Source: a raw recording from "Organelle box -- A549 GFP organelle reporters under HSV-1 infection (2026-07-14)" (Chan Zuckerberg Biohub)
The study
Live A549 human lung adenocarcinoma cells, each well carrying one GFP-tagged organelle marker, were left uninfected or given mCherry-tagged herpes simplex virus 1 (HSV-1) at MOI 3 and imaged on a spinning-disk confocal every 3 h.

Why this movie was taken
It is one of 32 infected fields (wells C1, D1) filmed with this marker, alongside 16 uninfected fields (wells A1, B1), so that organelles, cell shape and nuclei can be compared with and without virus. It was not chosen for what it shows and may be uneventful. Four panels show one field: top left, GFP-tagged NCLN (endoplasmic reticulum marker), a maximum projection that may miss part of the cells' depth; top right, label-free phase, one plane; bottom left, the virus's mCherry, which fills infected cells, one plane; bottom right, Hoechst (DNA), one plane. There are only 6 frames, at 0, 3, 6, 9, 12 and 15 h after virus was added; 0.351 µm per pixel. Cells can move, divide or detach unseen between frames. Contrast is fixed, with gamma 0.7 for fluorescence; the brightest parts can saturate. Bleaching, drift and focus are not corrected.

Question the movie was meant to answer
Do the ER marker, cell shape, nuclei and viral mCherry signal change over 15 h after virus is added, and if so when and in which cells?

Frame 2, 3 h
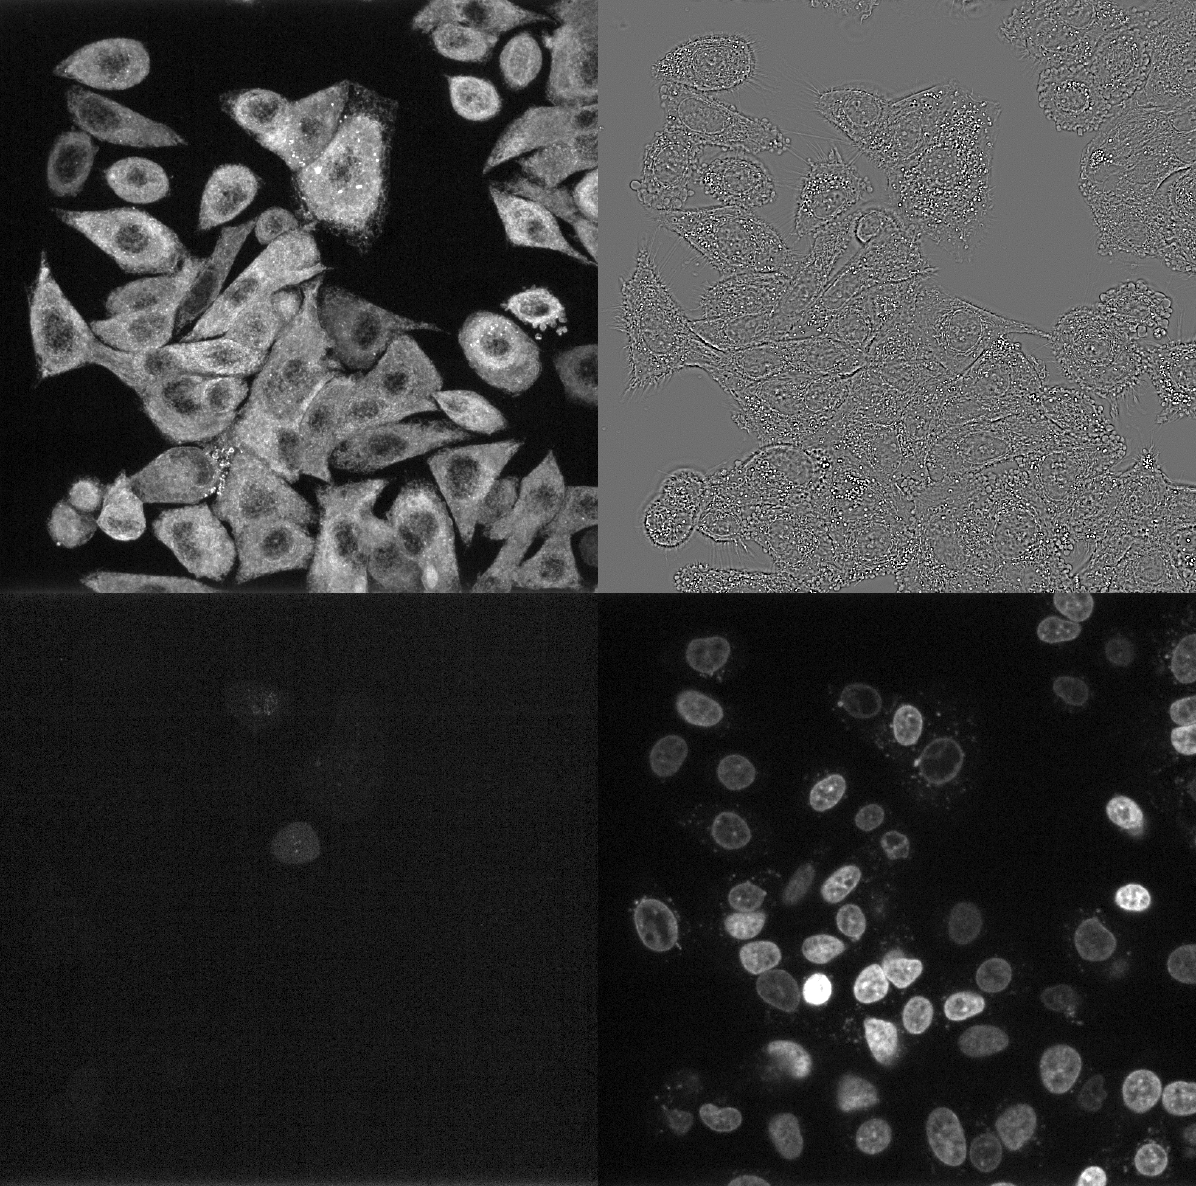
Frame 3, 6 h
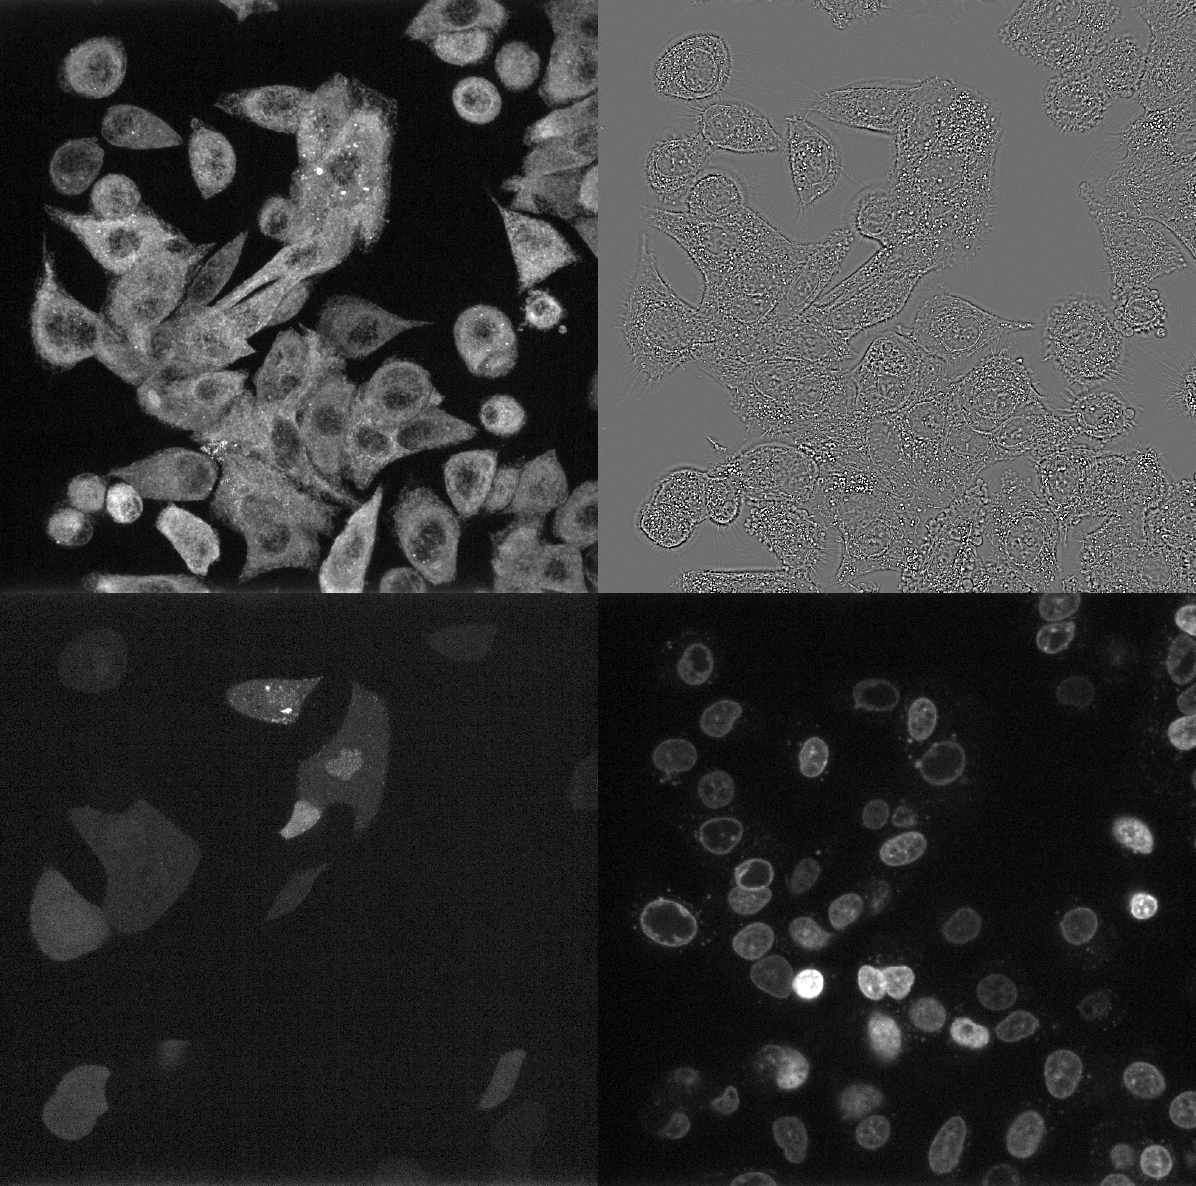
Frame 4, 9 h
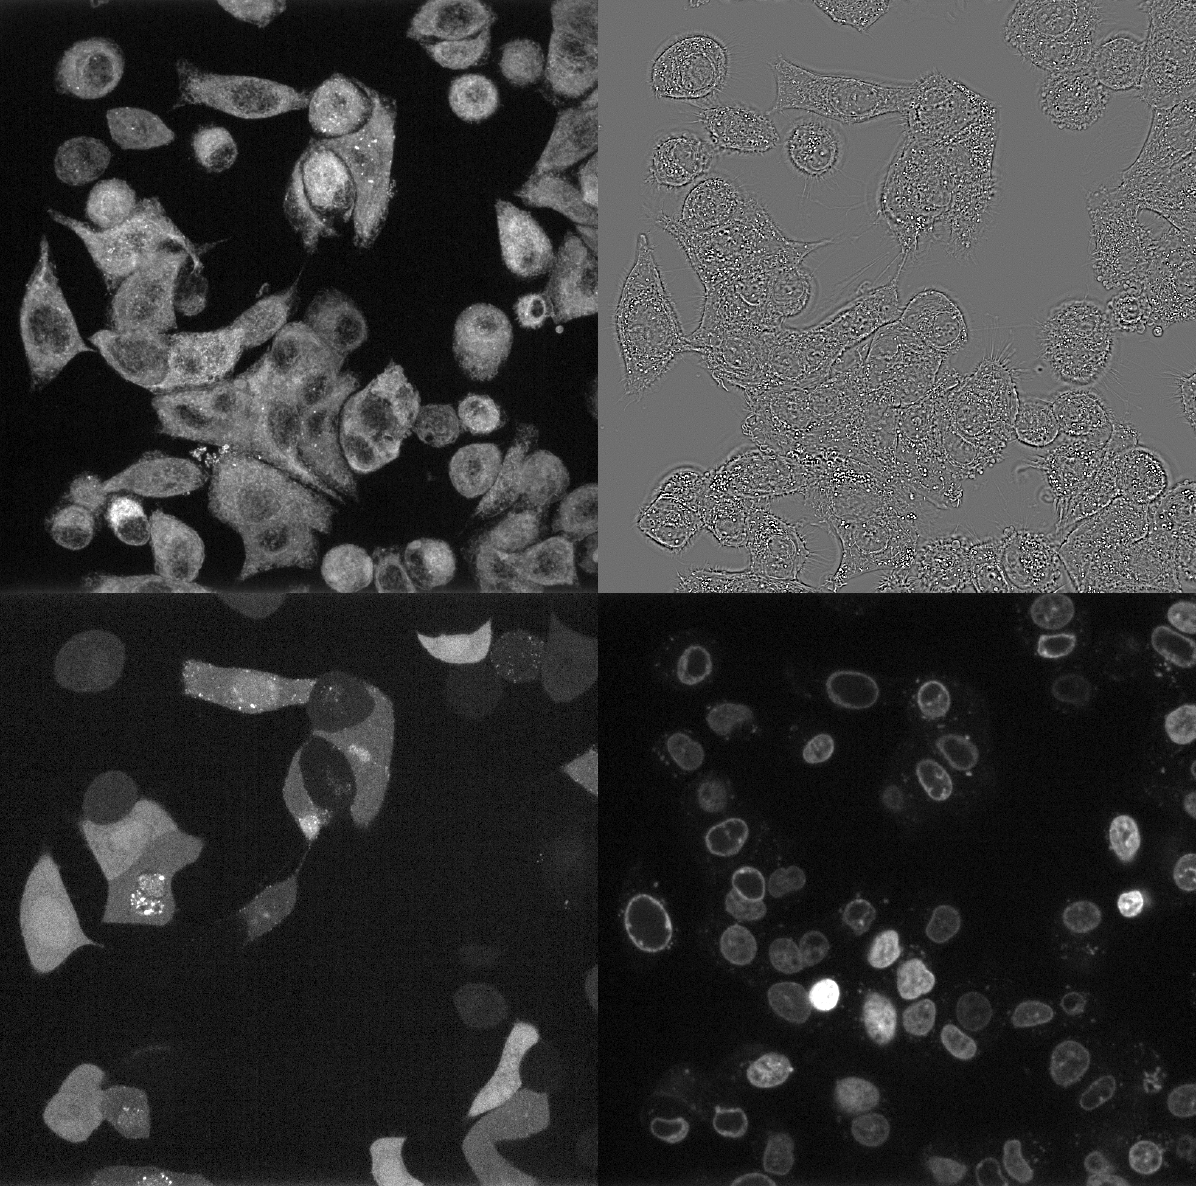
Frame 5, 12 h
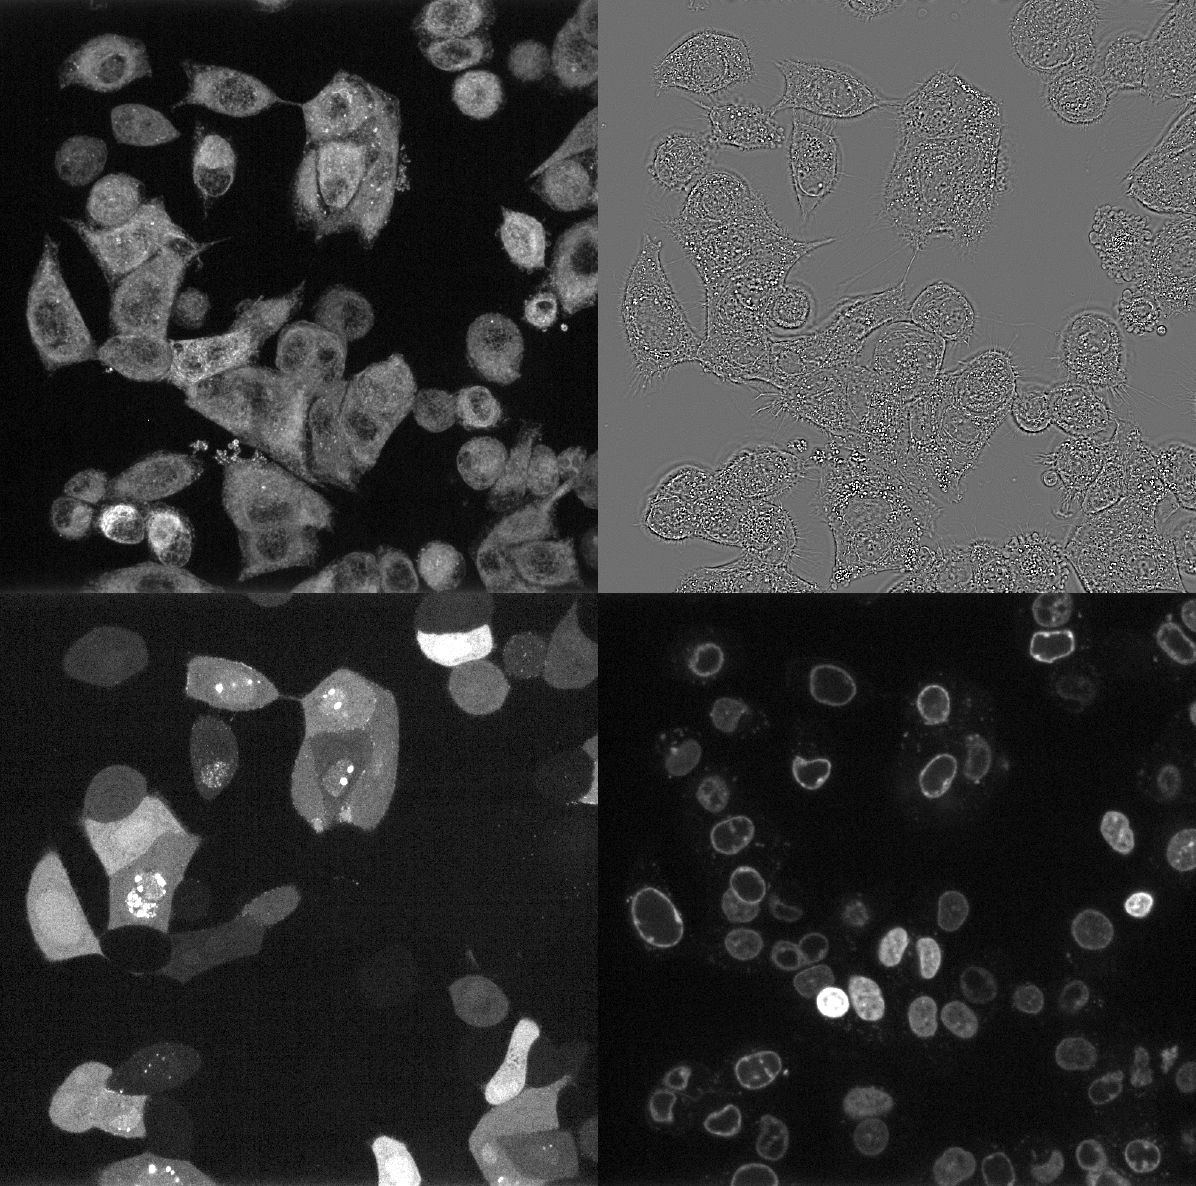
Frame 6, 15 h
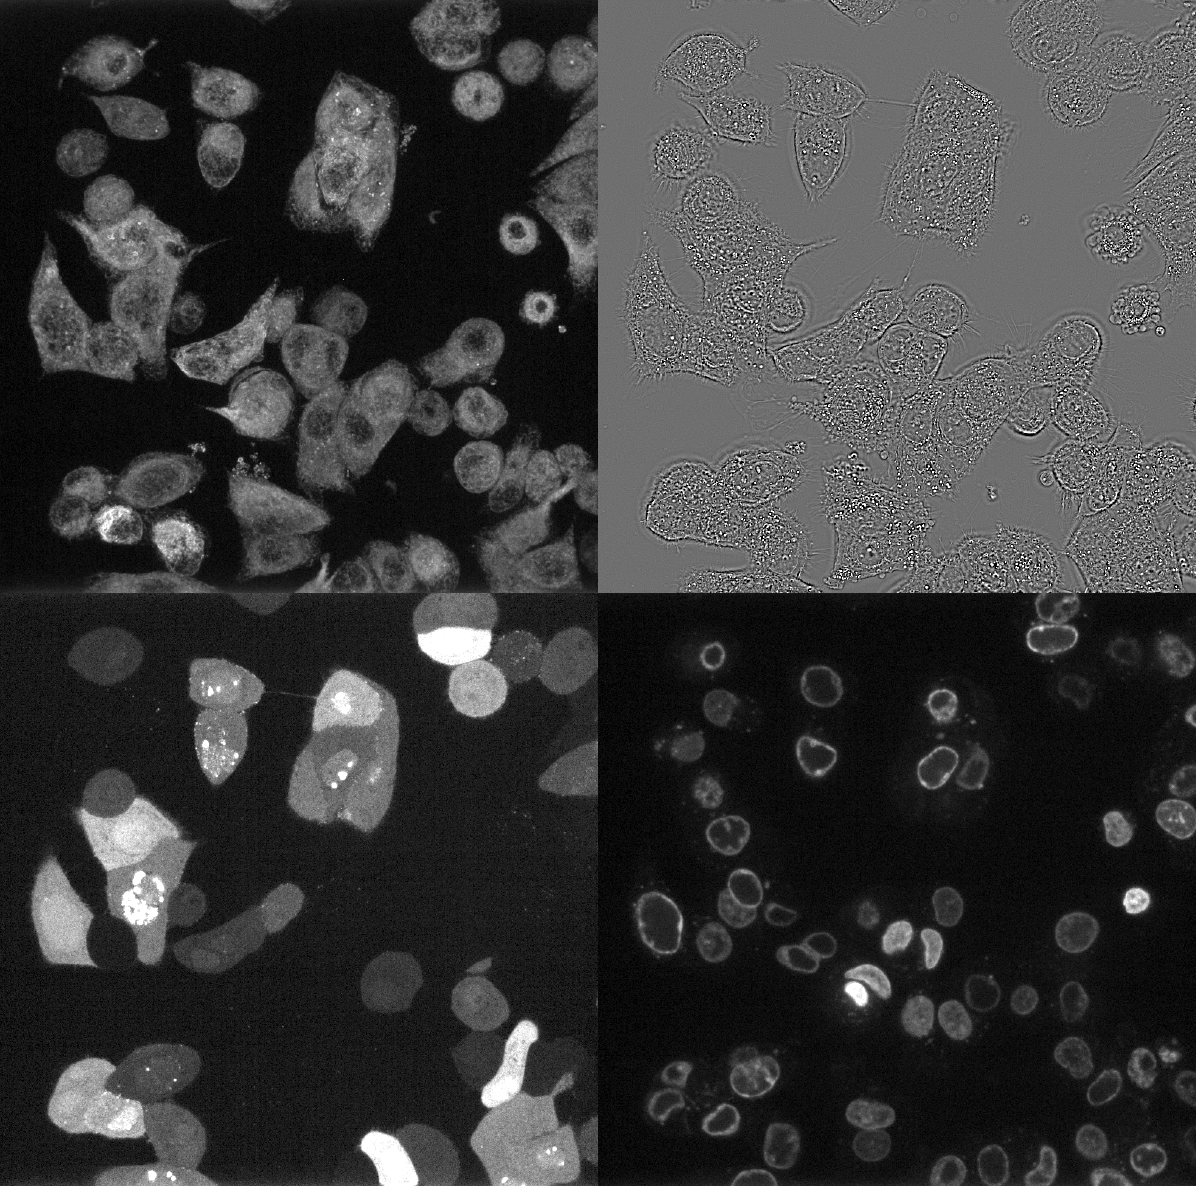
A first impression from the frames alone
ER marker reorganises before the viral reporter is detectable or strong. Seen: the upper-left cell packs NCLN into a one-sided cap at 9 h without clear mCherry, then is positive with a Hoechst rim at 12 h. The two-nucleus cell has coarse NCLN at 9 h while negative and becomes positive at 12 h. A lower-left cell packs NCLN at 12 h with mCherry barely above background and fills by 15 h. Known: HSV-1 makes its glycoproteins at the ER and its capsids leave through the nuclear envelope. Inference: in some cells ER remodelling may be an earlier or more sensitive sign of infection than this reporter. Rounding with an off-centre nucleus could produce some caps, but it explains the coarse texture in a spread cell less well. There are only three cells at 3 h spacing.

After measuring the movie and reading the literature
ER caps sometimes appear before the virus's glow
In 3 of about 65 followed cells in herpes-infected wells, the endoplasmic reticulum was already packed to one side of a shrunken cell in the last image before the virus's red reporter could be detected; the other cells turned red without a clear cap first, so this is not shown to be a general early sign of infection.

The general claim fails its available test: about 1 of 63 automatically tracked cells that turned positive had a clear ER cap in the frame before. Adding two cap cells the tracker missed, the sequence is seen in about 3 of 65. The tests that would show cause (finer sampling, ICP4/ICP8 staining, drug-rounded uninfected cells) cannot be run on this data.

The upper-left cell is the best example. It is spread at 0 h, shrunken and evenly labelled at 6 h, then round at 9 h with NCLN in one half and the nucleus in the other. mCherry equals local background at 9 h (z=-0.1) and is strong at 12 h (z=26). Its Hoechst rim is also absent at 9 h and present at 12 h.

The reader's other two cells do not carry the claim. The two-nucleus cell is negative at 9 h, but its coarseness is ordinary (72nd percentile of 277 uninfected nuclei) and rises only with mCherry. The lower-left cell's clear cap arrives with mCherry at 7.6 sd. I added a neighbour capped at 6 h and one cell in field_C_1_8, another well. A second cell there ran the other way, mCherry first.

Isolated converters were no more polarised than other negative cells (p=0.76). A within-frame ring signal (p=0.001) was not detected within rounding strata. Cells about to turn positive already had dimmer Hoechst and a higher Hoechst rim ratio, so the ER is not shown to lead other signs; the reporter may simply lag. Uninfected fields showed no cap but offered only 5 isolated round cells.

Could processing have made it? A maximum projection of a tall, rounded cell can exaggerate a cap by stacking ER beside an off-centre nucleus, and could blur others. It cannot make mCherry absent. A single mCherry plane could miss signal, but the nuclei lie in the single Hoechst plane and the reporter fills whole cells. Downscaling, gamma and 3 h excerpting set the detection floor and could turn a short lag into an apparent lead.

Seen: three caps below the mCherry floor. Inferred: infected cells round early and heap their ER while the reporter accumulates. Untested: virus causation and mechanism; ICP0's microtubule dismantling (PMC2882321) is only a lead, and the reporter's promoter is unstated.

The nearest opened work is PMC7948757, which stages shape and organelle changes against viral reporters; PMC9262197 notes known ER condensation at the nuclear rim. What is left as new is the order in three cells.

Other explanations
1. Rounding with an off-centre nucleus, unrelated to virus (0.2). For: caps were seen only in rounded or shrunken cells; ring polarity predicted conversion (p=0.001, one of seven features), but no polarity association was detected within strata of ring occupancy, a proxy for rounding (ring dipole p=0.15, 0.40, 0.93; cell-only measures p=0.38-0.85). Against: many rounded reporter-negative cells and the few uninfected round ones are not capped. The deciding control, drug-rounded uninfected cells, is not in this dataset.
2. mCherry missed because it is one plane (0.05). Against: the nuclei of these cells are seen in the single Hoechst plane and mCherry later fills the whole cell. Heights of the two planes are not given, so not fully excluded.
3. ER change as a specific, generally earlier marker than the reporter (0.05). Against: isolated converters 0.040 vs non-converters 0.050 dipole (n=13 vs 47, p=0.76), CV p=0.27, coarseness p=0.29 and p=0.74; one cell in the reverse order; Hoechst features also precede the reporter. For, weakly: dipole >0.1 in 2 of 13 converters and 2 of 47 others, not tested, and by eye only one of those two converters is a cap.
4. Identity errors across 3 h gaps (0.05). Most plausible for the two-nucleus cell; cell 1 and the field_C_1_8 cell are isolated.

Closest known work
Nearest opened: PMC7948757 (passages): dual-reporter HSV-1 in fibroblasts; cells are rounded at stages 3-4, changes starting at stage 2; organelles gather near the nucleus. Same: ordering organelle and shape change against viral reporters in single cells. Different: timing is set by ICP0/gC; the passages read do not describe an NCLN/ER cap before a reporter.
PMC9262197 (passages): says ER condensation around the nuclear rim in HSV-1 infection was already known, in a sentence citing refs 17 and 18 (18 is Maeda et al. 2017). Same: ER rearrangement. Different: rim, not one-sided cap; no reporter order. Maeda et al., PMC5446647: not in the open collection, not read, so a description of caps there is possible.
PMC5676043 (passages): tagged host proteins live; SLTM/YTHDC1 foci occasionally in ICP8-negative cells. Same: host change before a viral marker. Different: nuclear proteins.
PMC2882321 (passages): ICP0 and microtubules; mechanism lead.
PMC6249643 (passages): HSV-1 cytopathic effect from 8-10 h, label-free; no ER.
PMC10374626 (passages) and PMC6080407 (passages): no cap timing in passages read.
Left as new: three cells with an NCLN cap before detectable mCherry.

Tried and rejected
- Tests the claim needs but this data cannot give: frames every 15-20 min, ICP4/ICP8 staining, z-stacks of mCherry, drug-rounded uninfected cells. Not run: the remaining 28 infected and 14 uninfected fields (five-movie limit).
- Ring dipole including background confounds ER polarity with rounding; effect not detected after stratifying. The lowest-occupancy stratum had only 17 converters, so power is limited.
- Within-cell dipole finds the upper-left cap but does not separate converters from non-converters.
- Coarseness: no excess.
- field_B_1_0 at 3 h looks like another focus or projection; excluded from most uninfected comparisons but not from the per-time coarseness table in a check.
- A telophase cell with a saturated neighbour scored falsely as polar in the control.
- Automatic tracking missed two of the three cap cells (movement over 22 px or edge exclusion), so the rate is approximate; caps were scored by eye, unblinded.
- P values are uncorrected; cells within a field are not independent.

